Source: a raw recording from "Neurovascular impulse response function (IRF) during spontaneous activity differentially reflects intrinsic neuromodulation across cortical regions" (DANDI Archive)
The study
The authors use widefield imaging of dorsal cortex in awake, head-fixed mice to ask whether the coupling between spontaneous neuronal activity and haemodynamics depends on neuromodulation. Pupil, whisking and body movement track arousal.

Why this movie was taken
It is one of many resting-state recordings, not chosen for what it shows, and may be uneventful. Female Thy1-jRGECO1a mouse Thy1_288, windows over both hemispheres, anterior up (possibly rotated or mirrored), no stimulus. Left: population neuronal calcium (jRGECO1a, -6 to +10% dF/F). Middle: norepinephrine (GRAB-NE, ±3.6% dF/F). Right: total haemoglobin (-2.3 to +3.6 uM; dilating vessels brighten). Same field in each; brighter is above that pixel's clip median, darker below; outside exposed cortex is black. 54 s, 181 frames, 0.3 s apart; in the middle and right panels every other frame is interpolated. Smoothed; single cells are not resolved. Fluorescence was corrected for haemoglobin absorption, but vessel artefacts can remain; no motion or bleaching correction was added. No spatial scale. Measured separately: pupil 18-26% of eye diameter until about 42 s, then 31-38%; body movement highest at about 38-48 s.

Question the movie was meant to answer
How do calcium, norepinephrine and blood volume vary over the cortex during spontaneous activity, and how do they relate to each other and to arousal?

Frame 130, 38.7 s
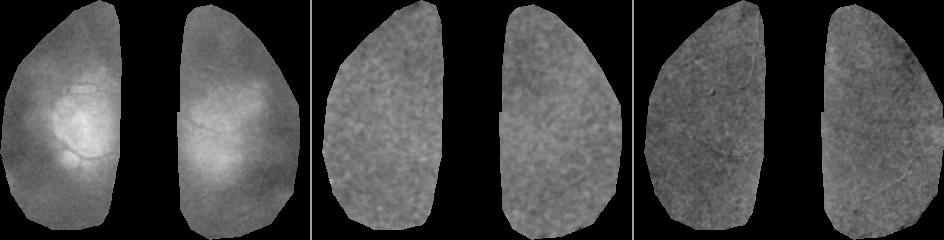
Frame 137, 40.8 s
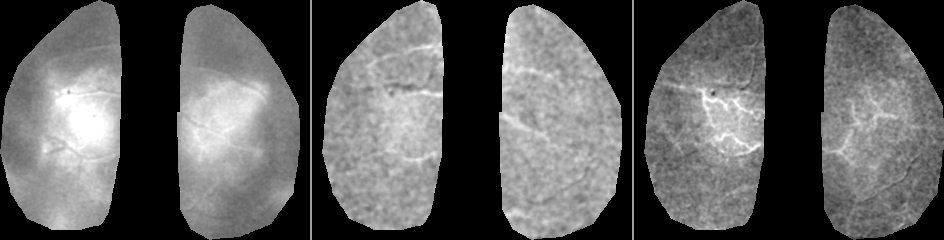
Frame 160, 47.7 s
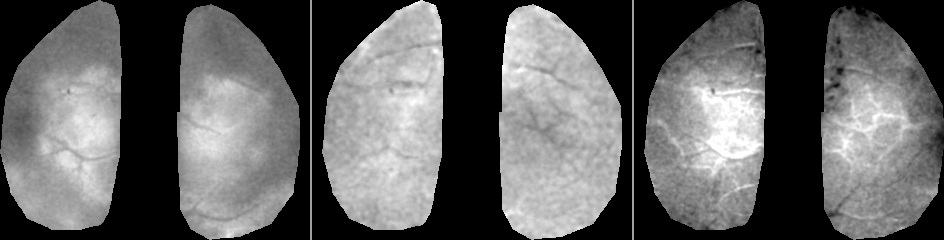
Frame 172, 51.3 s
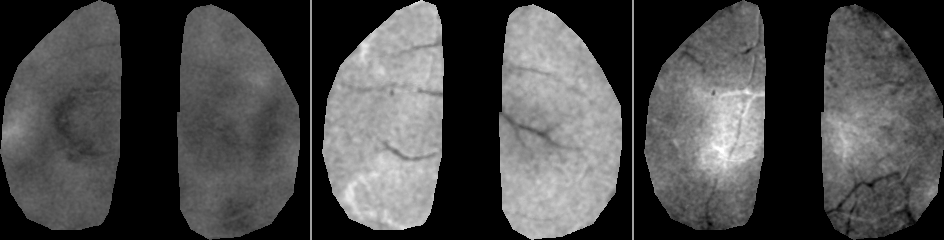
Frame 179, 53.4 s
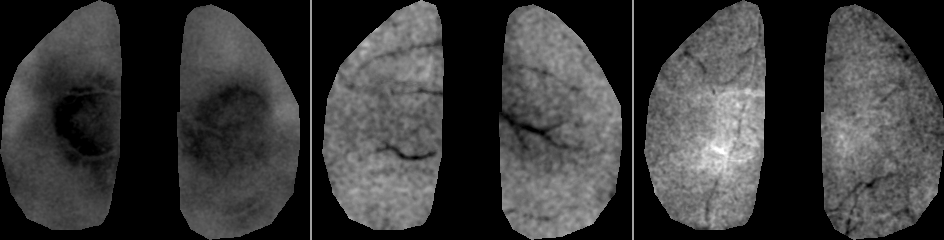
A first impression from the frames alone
The sustained movement episode is a sequence of cortical modules rather than one medial state. Seen: the calcium hotspot changes place while the medial territory stays active. It is the interior at 40.8 s, adds the anterolateral corner at 43.2 s, is patchy in the corner and satellite at 44.7 s, moves to the rim, satellite and posteromedial cortex with a relatively spared interior at 46.2 s, and is mainly the satellite at 49.2 s. The notes average this as waxing and waning medial activity. Inference: neurons may be following different body parts or behavioural phases, such as limb movement giving way to whisking, or sensory feedback following motor commands. A medial mean would hide this, and the strong correlation with body movement could combine several distinct correlates.

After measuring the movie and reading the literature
Brain hotspots shift during movement, without fixed order
During one long movement bout in one mouse, a region of sensory-motor cortex brightened and dimmed mostly as one unit; one small patch within it grew relatively stronger halfway through, but shifts of that size also happen before the bout, and a second bout in the same mouse did not show this one.

No body-part video is available, so the proposed cause, different body parts driving different modules, could not be tested. The order also failed its one available repeat: 0 of 1 further bouts in this mouse.

When the mouse moved for about ten seconds, a medial sheet of sensorimotor cortex lit up on both sides. The first reader saw the brightest spot wander and proposed a sequence. The individual maps are broadly there, but most of the order is not. The territory's parts pulse together without measurable delay at 0.3 s sampling, and one fixed map accounts for 96% of the uncentred power. The corner, said to join at 43.2 s, was at the display ceiling from 39.0 s. The interior, said to give way, leads again at 47.4-47.7 and 49.5 s. Rim, corner and posteromedial changes relative to the interior are no larger than earlier ones.

One part survives as a description. The satellite was weaker than the interior before 44 s (5.8 against 7.9%) and stronger afterwards (8.5 against 7.0%), leading in 18 of 21 frames and in all seven 0.9 s bins. Removing clipped frames does not change this. For that region alone the step is unusual (3.5% against at most 2.4%). But it was chosen after viewing. Allowing for any tile in the territory, 8 of 18 earlier windows hold a shift at least as large. Several factors are needed to predict held-out pixels (R2 0.58 with one, 0.71 with three), so the territory is not strictly uniform; yet factors learned before the bout capture 78-83% of its centred variance.

In the same mouse's other bout, rim and interior alternate and the satellite never leads by 1% (0 of 28 frames). In another mouse the bout's shift is unusually large but posterior. No common order was found.

The cause of the satellite change is open. It does not follow body movement or whisking over the clip (r 0.13 and 0.02), though these are 2 s averages. Norepinephrine and blood volume differences go with it (0.71 and 0.51); the sign opposes under-corrected absorption, but crosstalk remains possible, and a motion proxy correlates 0.31 in one axis. Keeping every third frame may hide faster order.

The general idea is known: spontaneous movement engages spatially heterogeneous groups (PMC11136495), recurring sequences exist at rest (PMC12871110), and regional averaging hides separate limb components (PMC7179949). The source abstract does not discuss it; the paper was not found. I score it low.

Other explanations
1. Ordered, repeatable module sequence (about 4%). For: interior-led then satellite-led in 0.9 s means. Against: 0 of 1 further bout in this mouse; corner maximal from 39.0 s; interior leads again at 47.4-47.7 and 49.5 s.
2. Body parts or behavioural phases drive separate modules in no fixed order (about 40% as cause of the satellite shift; compatible with the best explanation). For: body movement peaks at 46-48 s and whisking at 48-50 s, late in the bout (record). Against: satellite minus interior has r 0.13 with body, 0.02 with whisking, 0.30 with pupil over the clip; partial correlations do not separate the regions. Untested: no limb video.
3. Haemoglobin or channel crosstalk (about 10%). For: satellite-minus-interior calcium correlates with that difference in HbT (0.51) and GRAB (0.71) during the bout, and 0.40 and 0.48 before. Against: under-corrected absorption should lower calcium where HbT rises. Overcorrection or crosstalk is not excluded.
4. Brain motion (about 5%). A vessel-gradient motion proxy correlates 0.08 and 0.31 (y, x) with the difference in the bout; the x value is not negligible. The patch is filled and lasts seconds.
5. Choosing stills from a fast-pulsing, clipped signal: explains the apparent corner step and much of the impression of order; not the change in satellite means, which survives removing clipped frames.

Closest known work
- PMC11136495 (opened, passages), nearest: two-photon mesoscope, head-fixed mice; spatially heterogeneous groups of dorsal-cortex neurons follow walking, whisking, twitch and pupil. Same: spontaneous movement engages several groups with different correlates. Differs: cellular, with video. Left as new here: only the description of one satellite patch gaining weight in one bout.
- PMC12871110 (opened, passages): widefield resting recordings with forepaw tracking; motifs described as characteristic sequences of activation. Differs: whole-cortex motifs, genotype comparison.
- PMC7179949 (opened, passages): LocaNMF gives several components per region and separate upper- and lower-limb somatosensory components; region averages discard this. Same: the methodological warning. Differs: mainly task data.
- PMC10120783 (opened, passages): widefield locomotion; activation differs between behaviour periods. Differs: no module order within a bout.
- PMC10073205 and PMC10097678: openings only; segregated forelimb modules and proprioceptive cortex.

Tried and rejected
- AR(1) null for the satellite step (0 of 5000): optimistic, since it uses the lower-activity period before the bout and a region chosen after viewing; superseded by the tile test, which does not find the bout unusual. By contrast 15 of 102 tiles exceed their own earlier maximum.
- Equal-length windows overlap, so 18 is not 18 independent samples.
- Phase-randomised trends: none significant.
- Body vs whisking partial correlations: body 0.66-0.82, whisking 0.39-0.62 for medial regions, no dissociation.
- Bilateral check: residual satellite vs right posteromedial 0.47, left vs right corner 0.11; right regions placed by eye, inconclusive.
- Five-factor NMF separated corner, interior, satellite and posterior parts; factor number arbitrary, descriptive only.
- First alignment script failed; redone by exhaustive shift, left vessel correlation only 0.59; 0 of 28 held under 3 px shifts.
- Excerpting: calcium keeps every third 10 Hz frame, so faster order is lost or aliased; the clip is 54 s of a 600 s recording; each pixel is relative to its clip median; smoothing, clipping at +10% and half-interpolated NE/HbT panels also limit timing. Leader identity depends on averaging: mixed frame by frame, two-phase at 0.9 s.

